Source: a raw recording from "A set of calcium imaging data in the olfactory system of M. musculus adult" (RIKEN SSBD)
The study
In vivo two-photon GCaMP imaging in adult mice of sensory neurons, their axon terminals in glomeruli, and mitral/tufted cells, comparing activity during nasal airflow and during odors at several dilutions. Most recordings are narrow strips scanned at about 28 Hz to follow single sniff cycles.

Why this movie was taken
One trial of the periodic versus continuous airflow comparison, with benzaldehyde 1:1000 and one artificial sniff per 0.6 s (inferred). The tissue is olfactory bulb, mitral/tufted dendrites in glomeruli (inferred). Both panels show the same 509 x 24 µm strip, 0.66 µm per pixel, enlarged 3x. Top: GCaMP fluorescence in gray. Bottom: dF/F against the 41-46 s mean, 4 µm blur: black no change, red +30%, yellow +80%, white +150% or more, blue -25%, cyan -50%. 188 frames, 0.106 s apart, each averaging 3 scans, cover 41.0-60.8 s of 315 s. First of six odor onsets at about 48 s, inferred, not recorded. No motion or bleaching correction; detector offset not subtracted.

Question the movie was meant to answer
Does fluorescence along the strip change with the sniff cycle or around the inferred odor time, and if so where, when and in which direction?

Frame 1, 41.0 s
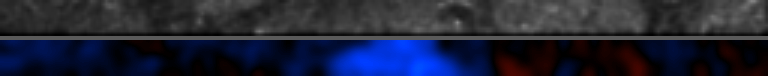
The tissue is the glomerular layer of the olfactory bulb, where sensory axons expressing the same odorant receptor converge on the apical dendritic tufts of mitral and tufted cells. Each inhalation carries odor to the receptors and also pushes on the sensory cilia; in other work this mechanical sensitivity is the likely main source of breathing-locked bulb activity [PMC8007577], so air alone can drive some glomeruli. Glutamate from the axons depolarizes the tufts and calcium enters, while periglomerular and short-axon cells restrain both sides by inhibition. GCaMP reports that calcium, smoothed by its own slow decay. Here one artificial sniff every 0.6 s should pace the input, and benzaldehyde will probably arrive near 48 s, testing whether odor adds to, reshapes or suppresses the airflow rhythm.

No odor is expected yet. The fine-textured neuropil divides into paler domains separated by darker gaps, probably neighbouring glomeruli with vessels or cell bodies between them. One domain, roughly 70 µm wide and so glomerulus-sized, sits about 20-25% below its own 41-46 s mean, while its neighbours lie close to theirs. Its tufts are therefore in a calcium trough and must rise above this level within the next seconds, either with each sniff or in a slower spontaneous fluctuation. Tissue movement is less likely, since the drop is confined to one domain, but a single frame cannot decide.

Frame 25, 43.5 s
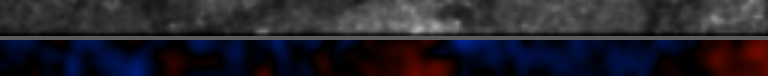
The glomerulus that began in a trough is cycling once per sniff. Its tufts peak about 20% above their mean at 41.2, 41.8, 42.5 and 43.0 s and empty to about 20% below it at 41.6, 42.2, 42.8 and 43.4 s, so the 0.6 s period appears directly and matches the inferred artificial sniff. By 43.5 s they are refilling for the next cycle. With no odor expected yet, airflow probably drives the sensory axons each time, while calcium clearance, perhaps helped by periglomerular inhibition, empties the tufts between inhalations.

The domain at the far right end swings only about 10% and is out of step, high at 41.1, 42.4 and 43.5 s, so it peaks roughly 0.1 s earlier in the sniff. The broad domain between them barely changes, by about 6% at most. Such different timing, with the dark vessel-like gap staying in place, argues against movement of the whole tissue.

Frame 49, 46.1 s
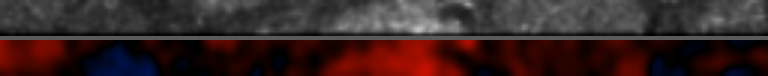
The most active glomerulus keeps cycling without expected odor, strengthening the case for sniff-driven input. Every 0.6 s its tufts fall about 20% below their mean and rise about 20% above it, as at the troughs of 44.0 and 44.6 s and the peaks of 44.8 and 46.1 s. Each rise takes only about 0.2 s and each decay about 0.4 s, as expected if every inhalation triggers a burst of sensory glutamate and calcium then clears. In other work, glutamate arriving on these tufts after an inhalation also rises fast and decays more slowly [PMC8059884].

The far-right domain, high at 44.1 and 44.7 s by 10-15%, again peaks about 0.1 s earlier in the sniff. The far-left neuropil and the broad domain, raised by about 10% or less, peak some 0.05 to 0.1 s later than the active glomerulus. Such lags probably reflect different receptor input or local inhibition, though slight breathing movement could contribute to the weakest swings.

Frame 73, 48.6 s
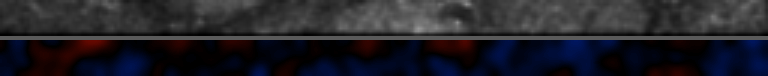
The most active glomerulus keeps its airflow rhythm through the inferred odor time, so benzaldehyde has no clear effect there yet. Its tufts complete a full cycle with every sniff, peaking near +20% at 46.6, 47.2, 47.9 and 48.4 s and falling to about -20% at 47.0, 47.6 and 48.2 s. The trough at 48.2 s, after the inferred onset, is as deep as the one at 41.0 s, so it is an ordinary pause between inhalations rather than odor-evoked inhibition. At 48.6 s calcium is already falling again through its mean.

The far-right domain reaches about +13% at 46.5 s and +12% at 48.3 s, near the top of its airflow range, and still peaks roughly 0.1 s earlier in the sniff. The far-left neuropil, raised by about 10% at 46.1 and 47.4 s, again peaks later. The broad domain stays slightly below its mean through the last sniff, lower than its previous rhythm predicts, but this is too weak to call suppression. Odor may not have arrived, or only one sniff may have carried it.

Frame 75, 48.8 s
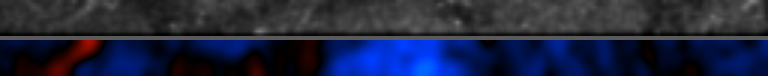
The most active glomerulus is emptying its tufts of calcium late in the airflow cycle. Dendritic calcium falls from near its mean at 48.6 s to about 16% below it at 48.7 s and 22% below it at 48.8 s, until the tufts are little brighter than their neighbours. The 0.6 s rhythm predicts a trough here, so clearance after a pause in sensory input explains the drop, perhaps sharpened by periglomerular inhibition.

The trough is no deeper than earlier ones, so it does not suggest odor suppression; a weak or missing rise near 49.0 s would. The broad domain also sits roughly 7% low, within its usual swing. In the far-left neuropil, a thin curved process stands out, about 15% above its mean while the tissue around it is slightly below. The texture around it has not shifted, so this may be a dendritic response just starting, although a rise this small in one frame is close to the noise.

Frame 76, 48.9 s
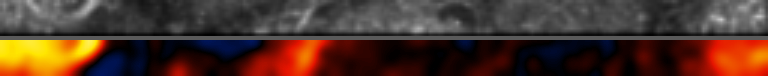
Odor-driven input has probably reached some glomeruli, about 0.9 s after the inferred onset. Dendrites in the far-left neuropil jump within 0.1 s from near their mean to roughly 65% above it, and about 80% along one curved process, far beyond any airflow peak noted so far. The far-right tufts climb from slightly below their mean to about +40%, more than twice their earlier maximum. A slender process beside the most active glomerulus also brightens, to about +30%. Fast, selective calcium entry fits synchronous glutamate release from benzaldehyde-responsive axons during an inhalation.

The glomerulus strongest under airflow only returns from -22% to about its mean, so its expected upstroke has begun, without suppression or clear odor excitation. The broad domain barely leaves its mean.

The curved process was already faintly raised at 48.8 s and now lights up in the same place, so that was probably the start of its dendritic response. The dark, vessel-like gap keeps its position, which makes movement a poor explanation; persistence over later sniffs would favour odor further.

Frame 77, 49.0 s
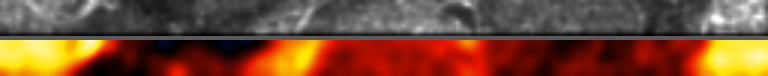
Odor-driven input is probably still building during this inhalation, at different speeds in different glomeruli. The far-right tufts more than double their response, from about +40% to around +90%, and their dendrites now stand out in raw fluorescence. The far-left neuropil climbs more slowly, from about +65% to +90%, having started first. Under airflow alone it lagged the far right by nearly 0.2 s, so leading here suggests benzaldehyde changes the timing as well as the strength of input, probably through receptor affinity. The slender process and adjoining neuropil climb to roughly +60%, while tissue farther left stays near its mean.

The most active airflow glomerulus refills on schedule, from -22% to about +20% in 0.2 s. That matches its ordinary peaks and argues against suppression. The broad domain rises only about 10%. Beside the dark, vessel-like gap, a bright rim jumps to about +45% and sharpens the outline of the gap, whose position shifts by no more than about 1 µm. This is probably a brief response of dendrites along its edge rather than tissue movement.

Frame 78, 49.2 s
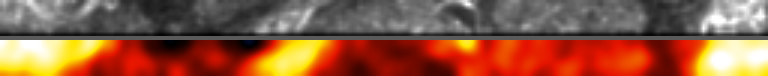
A slower, probably odor-driven response now appears in the broad domain, which barely followed airflow. Its tufts rise together from about +10% to +30% within 0.1 s, the largest rise noted there so far, and the rise fades at the dark gap bordering the domain. It lagged under airflow too, so benzaldehyde may be amplifying an already late input, perhaps through low-affinity receptors or delayed excitation by external tufted cells.

The most active airflow glomerulus instead slips from about +20% to +16%, the start of its usual decay. Neighbours moving in opposite directions argue against a whole-field brightness change or focus shift.

The far-right tufts climb further, to roughly +130%. The outer far-left neuropil also keeps filling, to about +110%, while its inner part only starts to respond, near +30%. The slender process gains to about +80%, and the rim beside the vessel-like gap reaches about +70%. Tissue between the far-left neuropil and the slender process begins a weak, patchy rise to about +15-20%, possibly spillover from out-of-focus dendrites.

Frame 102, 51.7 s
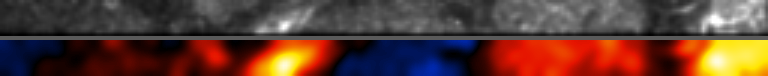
The odor-responsive glomeruli now separate by how long they stay active. The broad domain lights up last but strongly, reaching about +115% at 49.4 s with individual dendrites standing out, then steps down through rebounds near +85% at 50.0 s and +70% at 50.4 s to about +30%. The outer far-left neuropil fires only once more, to about +70% at 49.7 s, and is back within its airflow swing by about 50.4 s. Such transience probably reflects receptor adaptation or periglomerular inhibition. The inner far-left neuropil peaks later and lower, near +70% at 49.4 s, and fades more slowly, so it probably belongs to another glomerulus.

The far-right tufts hold near +120-140% until 50.0 s, then break into sniff pulses. They empty to about +50% at 50.3 and 51.0 s and refill to +105% and +120% at 50.6 and 51.3 s, so each inhalation renews the excitation. The slender process pulses with them, more shallowly.

The airflow glomerulus keeps swinging. One cycle is smaller, from about -13% at 49.5 s to +15% at 49.7 s, possibly through brief lateral inhibition or light from its bright neighbours, but the peaks at 50.2 and 50.8 s reach about +25%. The rim beside the dark gap is back to its mean by 50.0 s, a brief response.

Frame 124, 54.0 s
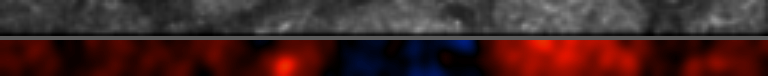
Odor-driven input now arrives in distinct sniff pulses that hold for two inhalations and then weaken. The far-right tufts peak near +125% at 51.8 and 52.4 s, then +105% at 53.1 s and +75% at 53.6 s. The calcium left between sniffs drains as well, from about +55% at 52.1 s to +25% at 53.4 s and +10% at 54.0 s. The loss probably reflects receptor adaptation, growing inhibition or fading odor; after longer exposure in other work, such adaptation arises mainly in the sensory neurons [PMC4585128]. The slender process weakens similarly, from about +70% to +15%.

The airflow glomerulus still swings between about +20% and -20%, so it shows no sustained suppression. Its troughs coincide with the far-right highs, which argues against shared focus drift; the far-right lead has grown from about 0.1 to 0.2 s, perhaps through stronger, earlier input.

The broad domain rebounds from below +20% at 52.3 s to about +50% at 53.1 s, so its decline is not a simple slow decay. The inner far-left neuropil briefly reactivates to about +25% at 52.8 s and +33% at 53.4 s, while its outer end keeps its weak cycling.

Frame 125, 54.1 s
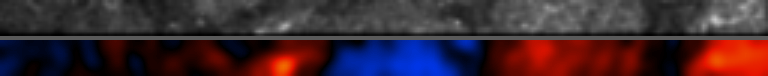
The far-right glomerulus is refilling with calcium at the start of another sniff, so the odor-driven response has not ended. Its tufts climb from about +10% to +33% within 0.1 s, and their dendrites brighten in raw fluorescence as well. The fall to +10% at 54.0 s was therefore mainly a trough between inhalations, deeper than the +25% trough before it. Synchronous sensory glutamate release probably drives this fast rise, although its peak is still to come, so this pulse cannot yet be compared with the last.

The most active airflow glomerulus empties at the same time, from roughly -3% down to -16%, as usual at this sniff phase. The far-right tufts thus begin rising while it is still falling, which supports their earlier timing and argues against whole-field drift.

The broad domain eases from about +20% to +16%, and the far-left neuropil slips to or just below its mean, probably because calcium is clearing. The slender process stays active, near +20%, and higher in its brightest part.

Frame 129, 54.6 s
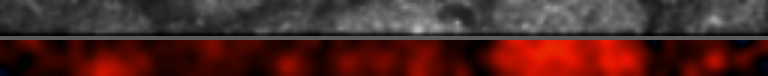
One inhalation now passes through the glomeruli in sequence, showing the timing differences within a single sniff. The far-right tufts peak first, near +63% at 54.2 s, then empty to around +8% by 54.6 s. Their troughs at 54.0 and 54.6 s match the 0.6 s rhythm. This peak is below the +75% at 53.6 s, so the weakening continues. Calcium also falls almost to its mean between sniffs, so the sustained part of the odor response has probably faded, leaving brief pulses of sensory glutamate.

The airflow glomerulus jumps from about -18% to +15% at 54.3 s, peaks near +23% at 54.4 s and begins to decay, the quick rise of its ordinary cycle. The inner far-left neuropil peaks with it, near +16%, and the broad domain creeps up latest, to about +26% at 54.6 s. Such staggering probably reflects receptor input and local circuitry. The slender process falls from about +23% to +10%, following the far-right tufts.

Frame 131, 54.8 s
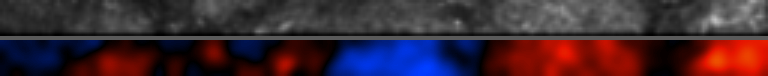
The next sniff is starting, and the glomeruli repeat almost the same pattern as one cycle earlier. The far-right tufts stay near +10% until 54.7 s, then jump to about +30% by 54.8 s as their dendrites brighten in raw fluorescence. They made the same rise near 54.1 s, one 0.6 s sniff before. Synchronous glutamate release from sensory axons probably drives this rise, though airflow alone never pushed these tufts so high.

The airflow glomerulus drops from about +10% to -5% and then -19%, reaching a trough as the far-right rise begins. Its calcium falls almost evenly from peak to trough. Simple clearance should slow with time, so input or residual firing may outlast the peak and then be cut off, perhaps by periglomerular inhibition.

The broad domain eases from about +26% to +18%, and the outer far-left neuropil slips slightly below its mean, its usual sniff trough. The broad domain thus retains some slow, probably odor-driven elevation between its late peaks.

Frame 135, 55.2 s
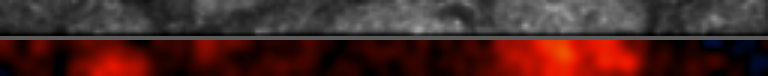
Benzaldehyde-linked drive to the far-right glomerulus is probably still weakening, while another sniff spreads through the strip in sequence. Its tufts peak near +42% at 54.9 s, below the preceding +63%, then empty within 0.3 s to their mean. The previous trough stopped near +8%, so little sustained calcium remains; receptor adaptation, inhibition or falling odor could each explain this.

The airflow glomerulus refills abruptly from about -10% to +17% between 54.9 and 55.0 s, holds for a frame and falls to +4%. Its drive thus looks unchanged by the fading response next door. The broad domain is again late, reaching about +27% at 55.2 s, as high as its last peak, so fading is not uniform across glomeruli.

The far-left neuropil is not among the latest responders here: its inner part already reaches about +26% at 55.0 s, ahead of the broad domain and more than in the previous sniff, and its outer end rises only weakly, to +10% around 55.1 s.

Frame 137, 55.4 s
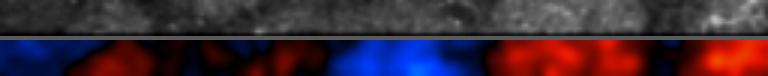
The third sniff in a row now fills the far-right glomerulus, and its upstroke is about as large as before despite the last peak's decline. Its tufts hold near their mean until 55.3 s, then jump to about +30% within 0.1 s as dendrites brighten in raw fluorescence. Matching rises near 54.1 and 54.8 s fit 0.6 s pacing, probably by synchronous glutamate release from sensory axons. The coming peak will show whether the drive is still fading.

The airflow glomerulus falls from about +4% to -11% and then -20%. The slight slowing near the bottom could mark calcium clearance once input has stopped, or the next upstroke already beginning within the frame.

The broad domain eases only to about +21%, much as at the same phase one sniff earlier, so its slow elevation persists without clear accumulation. The outer far-left neuropil dips about 8% below its mean, its ordinary airflow trough, while its inner part stays near +10%, so only the inner part keeps a small odor-linked elevation.

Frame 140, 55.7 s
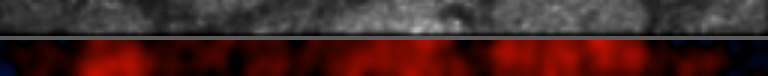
The far-right glomerulus is losing benzaldehyde-linked drive, which this third peak makes clearer. Its tufts reach only about +31% at 55.5 s, after peaks of +63% and +42%, then fall to about +14% and to their mean by 55.7 s. Each upstroke starts alike, so input probably ends sooner or recruits less firing, through receptor adaptation, inhibition or falling odor.

The airflow glomerulus refills on schedule, from about -20% to near its mean at 55.5 s and +21% at 55.6 s, so inhalation itself has not weakened.

The broad domain breaks its late pattern: its dendrites brighten with the far-right tufts at 55.5 s, to about +35%, then ease to +16%. Its timing thus varies between sniffs, perhaps through external tufted cells. The inner far-left neuropil reaches only about +17% at 55.7 s, weaker and later than one sniff ago.

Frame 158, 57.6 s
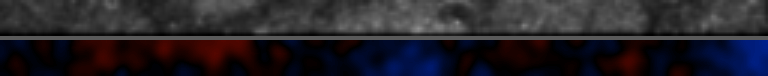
Most odor-driven calcium has probably drained from these tufts, leaving an airflow-like rhythm in some glomeruli. The far-right tufts peak at only about +23%, +19% and +18% at 56.0, 56.7 and 57.3 s, just above their airflow maximum, and fall 5-8% below their mean between these highs. Adaptation, inhibition and odor washout remain indistinguishable.

The broad domain departs from this decline. Its tufts sit near +11% at 56.5 s, climb to about +39% at 56.9 s and stay raised through a whole sniff before dropping to near their mean by 57.6 s, the lowest since odor responses began. The inner far-left neuropil also peaks at 57.0 s, near +21%, then skips the following sniff. Such brief, uneven recruitment suggests variable local excitation, perhaps through external tufted cells.

The airflow glomerulus still fills and empties fully with each sniff, between about +15 to +20% and -20%, so its inhalation-driven input has not weakened.

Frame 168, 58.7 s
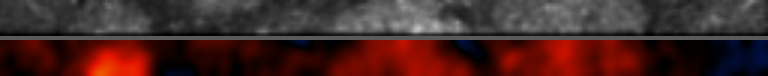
Sniff-driven input to the airflow glomerulus is intact. Its tufts fall to about -18% at 57.8 s, jump to +12% by 57.9 s and +19% at 58.1 s, empty to around -21% at 58.4 s and refill to about +20% by 58.6 s, as large a cycle as before odor. The far-right tufts again lead, near +18% at 57.8 s and +10% at 58.5 s with a trough below their mean between, so they now look much as they did under airflow alone.

The inner far-left neuropil instead reactivates abruptly, from near its mean at 58.5 s to about +21% and +26% in the next two frames, with a matching rise in raw fluorescence. The broad domain climbs with it, more weakly, to about +16%. The previous sniff raised both only to about +7%, no more than airflow did, so these late responders still engage unevenly. Their joint rises, here and at 57.0 s, suggest shared residual odor input, or bursting of external tufted cells that only some inhalations trigger.

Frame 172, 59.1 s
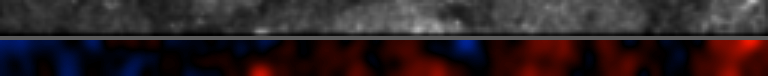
A full sniff cycle now shows fast filling and slower emptying in the airflow glomerulus, without odor enhancement. Its tufts fall from about +16% at 58.7 s to near their mean, then -13% and -20% at 59.0 s, before jumping to roughly +5% within 0.1 s. Troughs at 57.8, 58.4 and 59.0 s fit 0.6 s pacing. The abrupt rise suggests synchronous sensory glutamate release; the decline is almost even and slows only at the very trough, where calcium clearance and the next upstroke may overlap.

The far-right tufts lead again, rising from about -8% at 58.8 s to +10% and then +13%, within their airflow range.

The late responders part ways after rising together. The inner far-left neuropil holds near +24% at 58.8 s but empties to its mean by 59.1 s, whereas the broad domain peaks near +19% and settles around +6%. Shared excitation may thus meet stronger inhibition, or faster clearance, in the far-left tufts. A small bright spot between them and the airflow glomerulus at 59.1 s lasts only two frames and could be a dendritic response or slight movement.

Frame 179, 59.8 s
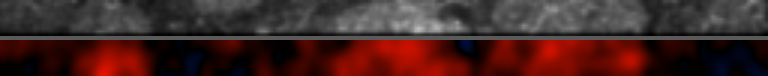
Two more sniffs pass through the strip, and the late responders largely skip the first but join the second. The far-right tufts lead both times, emptying from about +13% to -8% by 59.4 s and refilling to +11% at 59.6 s. The airflow glomerulus follows, peaking near +20% at 59.2 s, falling to about -18% at 59.6 s and recovering to about +19% by 59.8 s, so its inhalation-driven input is unchanged.

The inner far-left neuropil reaches only about +8% in the first sniff. In the second it rises to about +10% at 59.6 s, while the airflow glomerulus is still in its trough, and to +18% at 59.7 s, so it is not always a late responder. The broad domain stays near +5%, then climbs to about +15% at 59.8 s. With strong rises at 58.7 s and now, two sniffs apart, some inhalations probably fail to recruit these tufts, perhaps because inhibition or external tufted cell refractoriness outlasts one cycle; two events cannot establish alternation.

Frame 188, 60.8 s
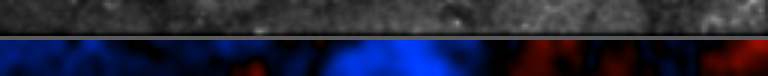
Airflow again dominates the strip about 13 s after the inferred odor onset, while the late responders mostly sit out this sniff. The airflow glomerulus empties from about +19% to -20% at 60.2 s, refills to +21% by 60.4 s and returns to -20% at 60.8 s. Its cycle is as large as before odor, so sensory drive by inhalation has lasted throughout. The far-right tufts lead, reaching about +16% at 60.3 s and rising again at 60.8 s, with no clear odor excess left.

The broad domain drains from about +17% to +4%, with only a slight bump near +12%, and the inner far-left neuropil reaches just +12% at 60.5 s. Weak and strong recruitment has thus alternated over the last four sniffs, from 58.7 s. However, the sniffs near 57.4 and 58.1 s were both weak in the inner far-left neuropil, so strict alternation does not hold, and inhibition or external tufted cell refractoriness outlasting one cycle remains only a possibility.

Benzaldehyde therefore probably added transient, glomerulus-specific excitation to a persistent airflow rhythm, without sustained suppression.

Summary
Sensory axons drive the mitral/tufted dendrites of each glomerulus, and local interneurons restrain both. Before the expected odor, airflow alone probably paced one glomerulus: its tufts cycled between about -20% and +20% every 0.6 s, rising in 0.2 s and decaying in 0.4 s. The far-right tufts swung by about 10% and some 0.1 s earlier, and the broad domain barely responded.

At 48.9 s the outer far-left neuropil jumped to about +65% and the far-right tufts to +40%; they reached about +110% and +130% by 49.2 s. The inner far-left neuropil and the broad domain followed, near +70% and +115% at 49.4 s. The outer far-left neuropil fired once more at 49.7 s and was back in its airflow range by about 50.4 s. The far-right tufts instead gave one calcium pulse per sniff, still about +125% at 52.4 s, that shrank to +30% by 55.5 s and nearly to their airflow range by 56-57 s. Adaptation, inhibition or odor washout could explain this fading.

The airflow glomerulus cycled throughout and was again near -20% at 60.8 s. Benzaldehyde thus probably added transient, glomerulus-specific excitation to a persistent airflow rhythm.

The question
The movie largely answers this. Sniff-paced change is clear: the airflow glomerulus repeats its cycle every 0.6 s, with troughs for example at 57.8, 58.4 and 59.0 s, and the far-right tufts rise before it, near 54.1, 54.8 and 55.4 s. The frame at 54.1 s shows this offset, and that at 55.7 s the reverse phase. In the sister trial with continuous airflow this rhythm is absent from the same glomerulus, which ties it to the artificial sniff rather than to heartbeat or tissue movement.

Fluorescence also rises from 48.9 s, about 0.9 s after inferred odor onset, first in the outer far-left neuropil, then almost together in the far-right tufts, slender process and rim of the vessel-like gap, and about 0.2 s later in the inner far-left neuropil and broad domain. The sister trial repeats much of this pattern, including the early outer far-left and late broad responses, about 0.3 s later, which favours odor over movement. The airflow glomerulus shows no clear odor increase or sustained suppression. Neither sniffs nor odor delivery were recorded, this is one onset in one trial, and movement is uncorrected, so benzaldehyde as the cause remains probable.

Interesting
1. The airflow glomerulus keeps its rhythm while neighbours respond strongly, apart from one smaller cycle at 49.5-49.7 s. Lateral inhibition between these glomeruli may be weak or brief. Confidence is high for the unchanged rhythm and low for the cause. Repeating all six onsets, a concentration series and blocking GABA receptors would test this.

2. The outer far-left neuropil responds almost at once and collapses within about 1.5 s, while the far-right tufts keep pulsing for about seven seconds. Glomeruli may differ in receptor adaptation or in periglomerular inhibition; in other work the glutamate reaching these tufts already adapts to different degrees over successive inhalations [PMC8059884]. Under continuous airflow the far-right response is smaller, near +60%, and over by about 52 s, so sniff pulses may prolong it. Confidence is moderate for the difference and low for the airflow effect, with one trial each. Imaging axon terminals and tufts together would separate input from local circuitry.

3. The broad domain and inner far-left neuropil rise together on only some late sniffs, roughly every second one from 58.7 s, but with two weak sniffs in a row just before. Inhibition or external tufted cell refractoriness may outlast one cycle, or recruitment may simply be irregular. Confidence is low. Recording airflow, varying the sniff interval and monitoring external tufted cells would test it.

